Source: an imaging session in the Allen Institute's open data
# Every trial won, by a neuron that did not take part

A mouse was asked to bring a water spout to its mouth with the activity of one neuron in its motor cortex. It was rewarded on all 26 trials that ran with the microscope on, yet the chosen neuron gave no clear burst during any of them. Its resting fluorescence began near the threshold and then crept above it, and the apparatus took noise and glow for activity.

Another cell in the same field did what the task wanted, although it controlled nothing. It switched on when the spout was pulled away, stayed on while the spout came back, and faded as the mouse licked. Around these two, nearly three quarters of the field seemed to respond at the start of a trial, but that response has the marks of the brain physically moving. This session offers no evidence of learning. It gives a close look at a few superficial motor cortex cells in a mouse whose spout came back whatever it did.

## The circuit and the task

Excitatory neurons in layer 2/3 of motor cortex combine input from sensory cortex, thalamus and each other, and pass the result to the deeper neurons that command movement. Their activity changes as animals learn. A brain-computer interface makes that learning easier to study, because the experimenter decides which cell matters.

In the published version of this task, a tone starts each trial. The fluorescence of one "conditioned neuron", once above a threshold, sets the speed of a water port that has ten seconds to reach the mouth. A lick then releases the water. The neuron must fall quiet before another trial can begin. Mice improve within tens of trials, the port moves in brief bursts of activity, and the conditioned neuron changes more than most of its neighbours (Daie and colleagues, 2026, bioRxiv preprint).

Here the animal was a water-restricted, five-month-old female whose excitatory neurons made the calcium indicator jGCaMP8s. Her previous training is not recorded. The imaged plane lay 122 micrometres deep in primary motor cortex, near the border of layers 1 and 2. It was scanned 58 times a second for 19 of the task's 21 minutes. Twenty-four targets, including the conditioned neuron, were read out live. Separately, 232 fluorescent spots were outlined afterwards. They are called sources below, because only half were classed as cells and many may be fragments or inactive structures.

Between trials the port stayed at the mouth. It was withdrawn about 0.74 seconds before the tone, so its departure was the first sign of a new trial. Twenty-two trials were imaged from before that moment.

## The conditioned neuron glowed but did not burst

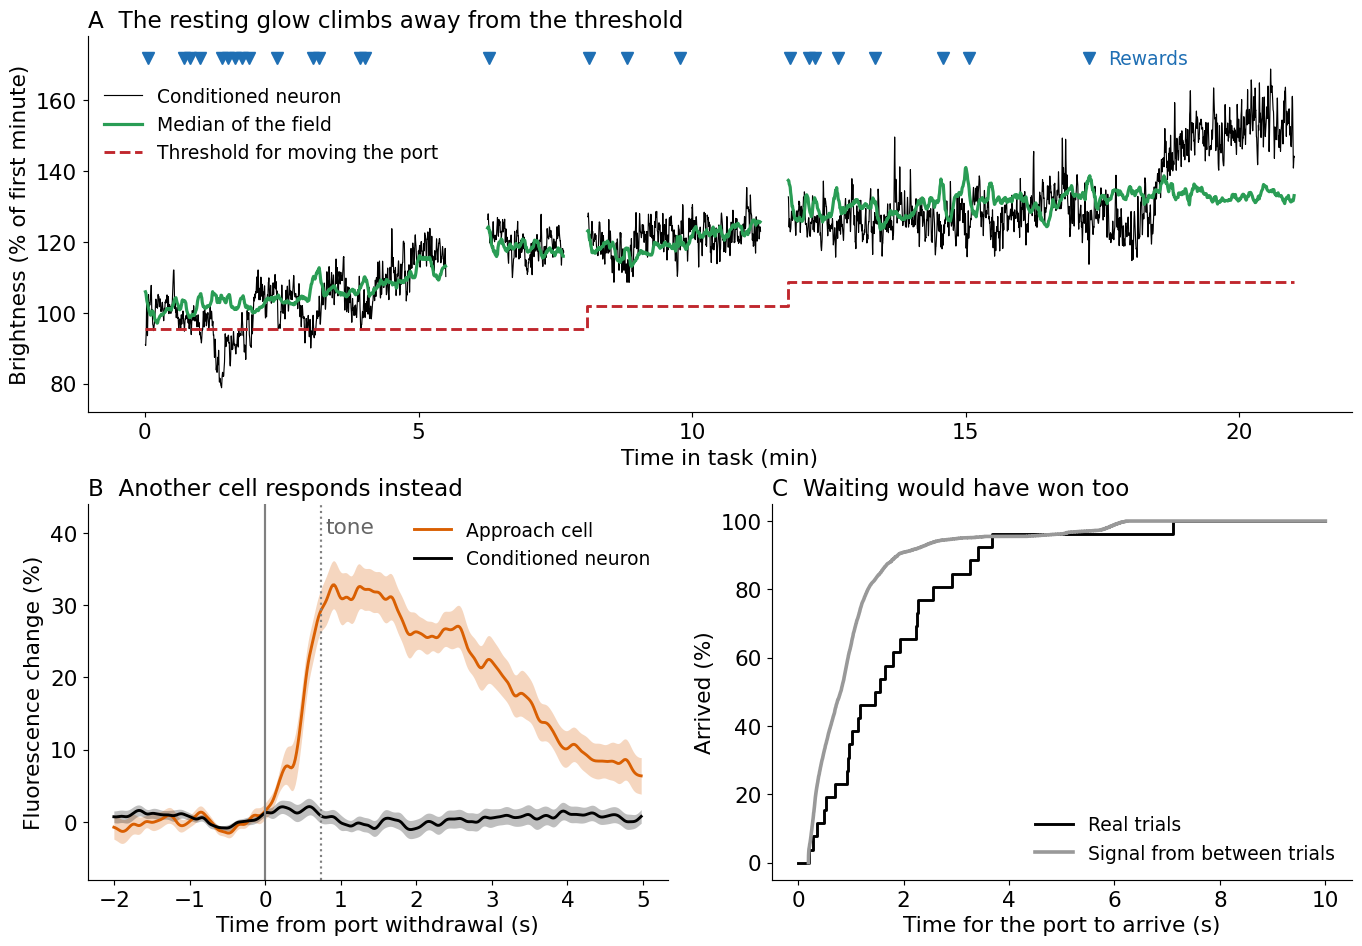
The conditioned neuron was alive, as far as its calcium signal can tell. It produced about a dozen small transients, typically 13% above baseline, but no clear one fell between a tone and a reward. Trials filled only 5% of the recording, so this does not imply that it was suppressed. While it was supposedly driving the port, its fluorescence was 0.8% below its running baseline, with a standard error of 0.6%. That value did not grow over trials.

No burst was needed. The threshold had been set at the cell's median resting brightness, so noise of about 4% from frame to frame was enough to cross it. The first 14 trials were won in four minutes, with the baseline within about 8% of the threshold on either side.

The baseline then climbed, ending 54% higher in the last minute than in the first. The threshold was raised twice and the port was made seven times less sensitive, but after the first four and a half minutes the neuron was commanding it forward 99% of the time. Stretches of its signal taken from between trials would have delivered the port every time, in a median of 0.8 seconds. Real trials took 1.5 seconds, probably slower in part because a trial could begin only when the control signal was low.

Could the mouse have learned to hold the cell at a steady high rate? The rest of the field argues against it. The median source brightened by 32%, the tissue around the sources by 31%, and 30% of sources brightened more than the conditioned neuron did. The neuron followed the field for most of the session. It pulled ahead only after the last reward, when brightness earned nothing.

Brightness in fact cost the mouse water, because the next trial waited for the signal to fall. Successive five-minute periods yielded 14, 4, 6 and 2 rewards, and the final wait lasted almost four minutes. Even the last 12 trials owed their start to the apparatus: three followed restarts of the microscope, and nine began when the control signal briefly stuck on a low reading. The intended link between a burst and a reward was missing, so there was little for the circuit to reinforce.

The cause of the brightening is unknown. It was uneven, with 13% of sources dimming, and it bore little resemblance to the pattern left by brief movements of the tissue (rank correlation 0.19). Slow tissue drift, an optical change and a rise in resting calcium all remain possible.

## One cell spans the time from withdrawal to licking

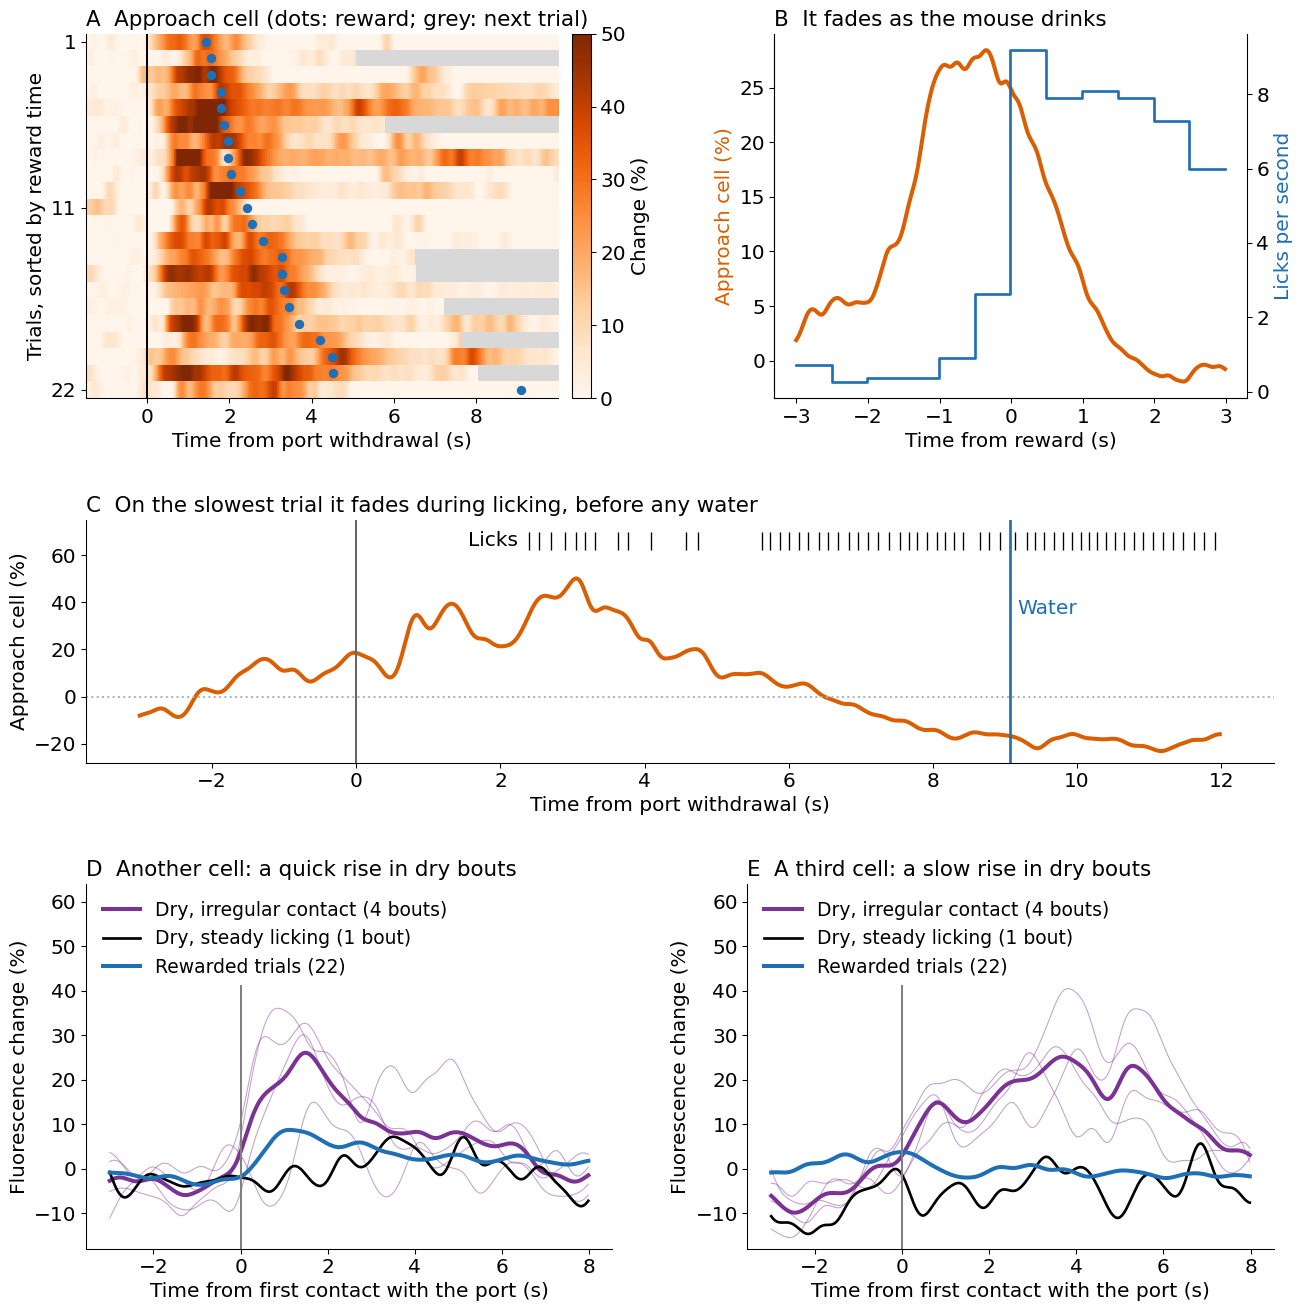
The clearest neural signal belongs to what can be called the approach cell. It responded on all 22 trials, by a median of 26% and never less than 16%. On average it showed no ramp before the port left. Its fluorescence began to climb about 0.2 seconds after withdrawal and was halfway up by 0.5 seconds. When the tone sounded it had already reached 86% of its peak, so the tone cannot be what starts it. The tongue first touched the port much later, a median of 2.3 seconds after withdrawal.

The response tended to last longer when the water took longer to come (rank correlation 0.3 to 0.6, depending on how its end is marked). It fell by half within about 0.7 seconds of reward. Two seconds after reward it was back at baseline, although the mouse was still licking six or seven times a second. Its size showed no clear trend across the session.

Water need not be what ends it. On 19 of the 22 trials the reward came within 0.4 seconds of the first lick, so the two are hard to tell apart. On the slowest trial, however, the port stalled within reach and the mouse licked it 37 times before being rewarded. The cell faded during that licking and was back at baseline 2.5 seconds before any water came. This one trial suggests that the cell marks the period before the mouse settles into licking.

A second trace, with independent measurement noise, followed the same course (correlation 0.81) and rose by 39%, against 4% in the tissue around it. The two are probably views of one neuron, perhaps including a dendrite, and are counted here as one. One other source behaved similarly but more weakly, rising by 14% on average.

The approach cell is not exclusive to the task. It brightened by up to 60% during a rest period beforehand, and by 16% or more on about 30 occasions between trials. It also became active at the start of two of five bouts of contact with a dry port. One guess is that it receives sustained input tied to orienting toward the port, such as whisking, a change of posture or arousal. It could also be following the sound of the moving port, the expectation of water, or touch, since in the published task a pole on the port meets the whiskers. These all coincide here and cannot be separated.

The published task deliberately conditions neurons with weak responses to trial start, because others can already drive the port without learning. The approach cell is an example of what that rule excludes.

## Two cells favour irregular contact with a dry port

The mouse made five long bouts of contact with the port between trials, when it held no water. In three of these, one cell rose by 18 to 25%, peaking within about two seconds of the first touch. It also rose by 6% over the first four seconds of drinking, but only 2% remained once fluctuations shared by the whole field were removed. Its dry responses survived that removal.

A further cell did not respond to drinking at all, but rose by 13 to 24% in four of the five dry bouts. It climbed slowly from a slight dip about two seconds before the first touch, and peaked about four seconds after it.

The bouts that drove these cells did not look like ordinary licking. During drinking, 92% of the intervals between contacts fitted the tongue's rhythm of about eight per second. In these four bouts only 15 to 55% did. The fifth dry bout was steady licking, and neither cell responded to it. Nor did either respond to the long run of unrewarded licks on the slowest trial, which argues against a signal of missing reward.

This is the weakest finding. Both cells stood out from randomly timed windows even allowing for the number of traces searched, but some other sources dimmed in the same bouts, and five bouts are few. The cells may follow a different movement of the mouth or paws, such as grooming that brushed the port. That is a guess.

## The field-wide response is probably a flinch

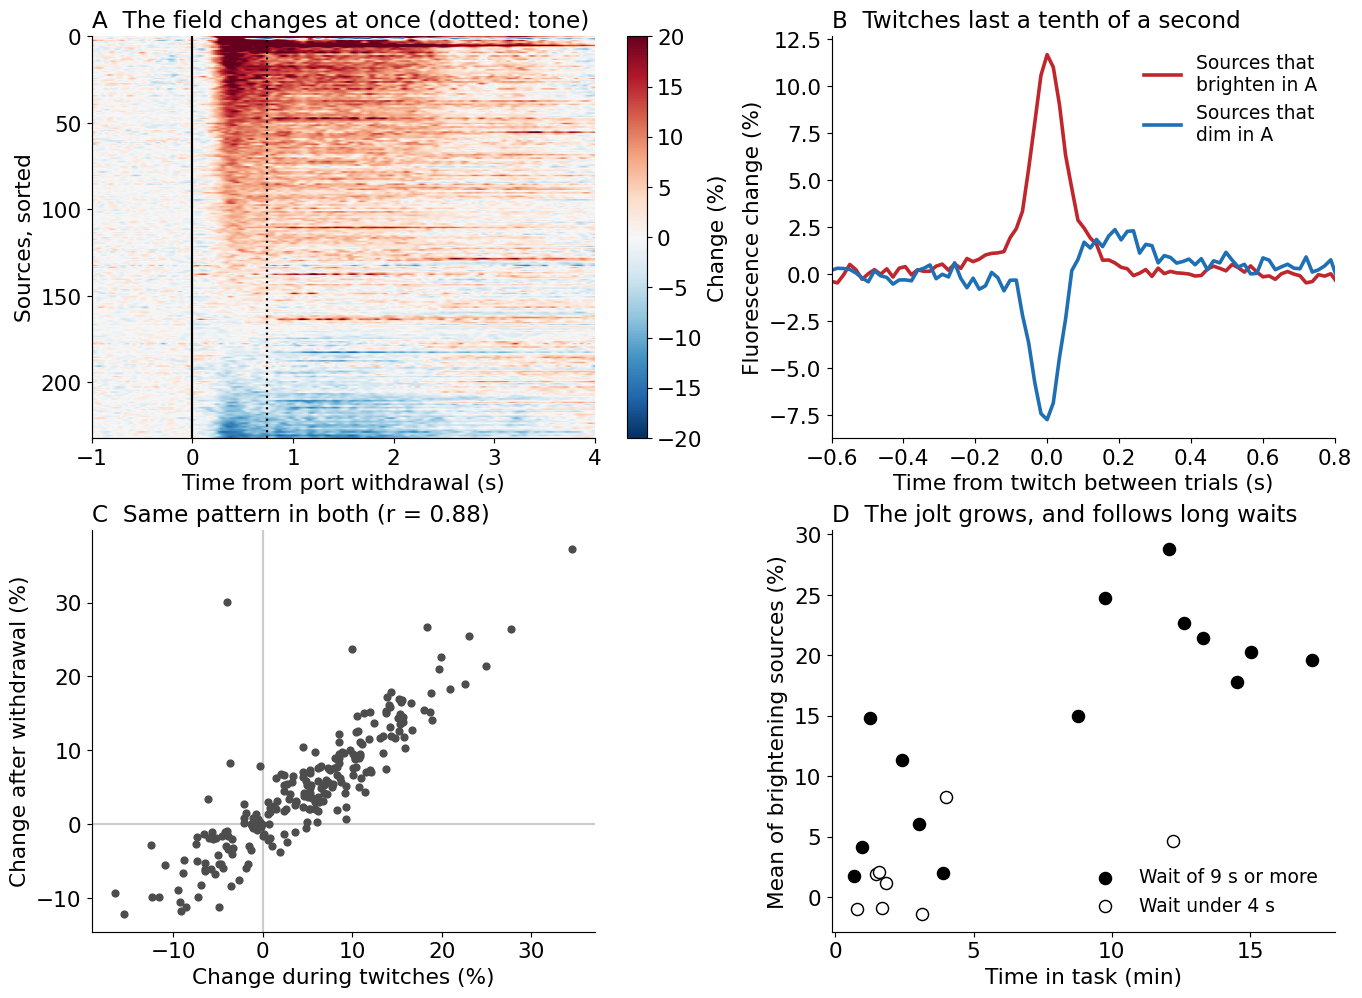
Within 0.7 seconds of withdrawal, 134 of the 232 sources brightened and 35 dimmed, by medians of 9% and 6%. At face value, 73% of the population was recruited by the start of a trial. Subtracting the glow of the surrounding tissue barely changed this.

Several features point instead to displacement of the tissue. Brightening and dimming were mirror images in time. After long waits both reached half size at 0.26 seconds and peaked at 0.36 seconds. Calcium enters a cell quickly and leaves slowly, so real excitation and suppression should not match so closely.

The same pattern also appeared during quiet waiting, in 82 twitches that each lasted about a tenth of a second. Sources that brightened in a twitch brightened at withdrawal, and those that dimmed in one dimmed in the other (correlation 0.88). Twitches fell by half in 0.06 seconds, whereas calcium transients in this field took 0.15 seconds or more. A faint version of the pattern, about 1% in size, even oscillated with the eight-per-second rhythm of the tongue.

Shifts of a few micrometres along the optical axis are known to make small structures brighter or dimmer, and so to imitate responses to behaviour (Ryan and colleagues, 2020, Journal of Physiology). The delay here suggests that the mouse reacted to the departing port and moved its own brain in doing so. The port's motor seems to have left a separate trace: three sources gave flashes lasting about 30 milliseconds, mostly while it ran, which look like vibration. No images or video were available to confirm either kind of movement. The jolt also lasted about two seconds, long enough to hide some real activity.

The jolt depended on circumstances. Brightening sources typically rose by 16% after waits of nine seconds or more, but by only 1.6% when the port left within four seconds of the last reward. Part of that gap reflects time, because the jolt grew through the session and seven of the eight short waits came early. Within the first five minutes the figures were about 7% and 1.5%. A mouse that has settled may startle more than one still drinking.

The nearly jolt-free trials are a useful test of the approach cell. It responded by 31% after long waits and 26% after short ones, a difference within chance. Its second trace, which picks up some of the jolt, gave 44% and 33%. The cell keeps responding when the jolt is nearly absent, which is the best evidence that its signal is neural.

## Clear activity is rare, and much shared variation looks mechanical

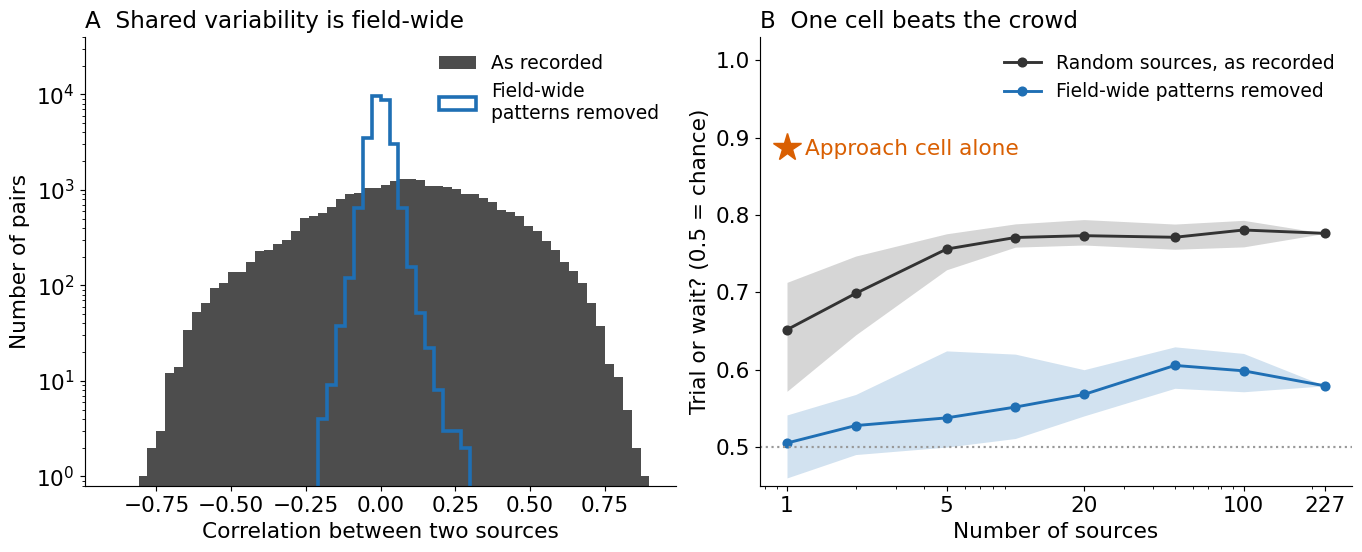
Clear calcium transients were rare. Seven of the 24 live targets had reliably more upward than downward events, at rates of 0.6 to 2.6 a minute. Once field-wide fluctuations were removed, only 11 of the 232 sources passed the same test, and four of those look mechanical. The same test for downward events picked out just two traces in all.

These counts are lower bounds on activity, and admitting smaller events raises the number of sources to about 40. The indicator can report single spikes under good conditions (Zhang and colleagues, 2023, Nature), but here a typical source carried 16% noise in each frame. Sparse firing, a plane at the upper edge of the cell body layer, a poor optical window and unhealthy tissue could each contribute.

The sources nevertheless appeared strongly coupled. Twenty-three percent of pairs correlated above 0.3, and 7% below −0.3. Just two field-wide patterns carried 37% of all variation. One resembled the twitch. The other often jumped almost instantly to a new level and stayed there, as expected if the microscope were correcting its focus. The apparent opposing groups are most simply explained as structures lying on either side of the focal plane.

Without the four strongest shared patterns, the typical size of a correlation fell from 0.19 to 0.02, and none of the 26,796 pairs of sources exceeded 0.3 over fractions of a second. This does not show that the cells act independently. About three quarters of what remained was measurement noise, and any true field-wide activity was removed along with the movement. The less noisy live targets still rose and fell together (median correlation 0.36), for reasons unknown. Assemblies of cells may exist here unseen.

## One cell tells more than two hundred

How many cells does it take to tell whether the mouse is in a trial or waiting? The score used here is the chance of ranking a moment from a trial above a moment of waiting, on trials the readout has not seen, so that 0.5 is guessing.

One random source scored 0.65 and five scored 0.76. Using 227, which leaves out the two approach sources and the three that vibrated, reached only 0.78. This early ceiling is what one expects when every source carries a copy of the same signal. Indeed, the two field-wide patterns alone scored 0.79, and without the shared patterns the whole crowd fell to 0.58.

The approach cell alone scored 0.89, and still 0.73 with the shared patterns removed. It was picked as the best cell in this same session, which flatters it somewhat. Even so, the trial information that can be credited to neurons sits mainly in one or two cells.

## What the session adds

In this one mouse, a superficial motor cortex cell picked up the earliest sign of a trial, half a second ahead of the official cue, and stayed active until the mouse settled into licking. Two other cells came on during a few irregular bouts of contact with the dry port. Published work proposes that learning in this task reroutes preparatory activity, present before a trial begins, toward the neurons that drive the conditioned one. The approach cell showed no such preparation, but it was active just when the port needed driving. The conditioned neuron showed no trace of its signal, and the rewards gave the circuit no reason to connect the two.

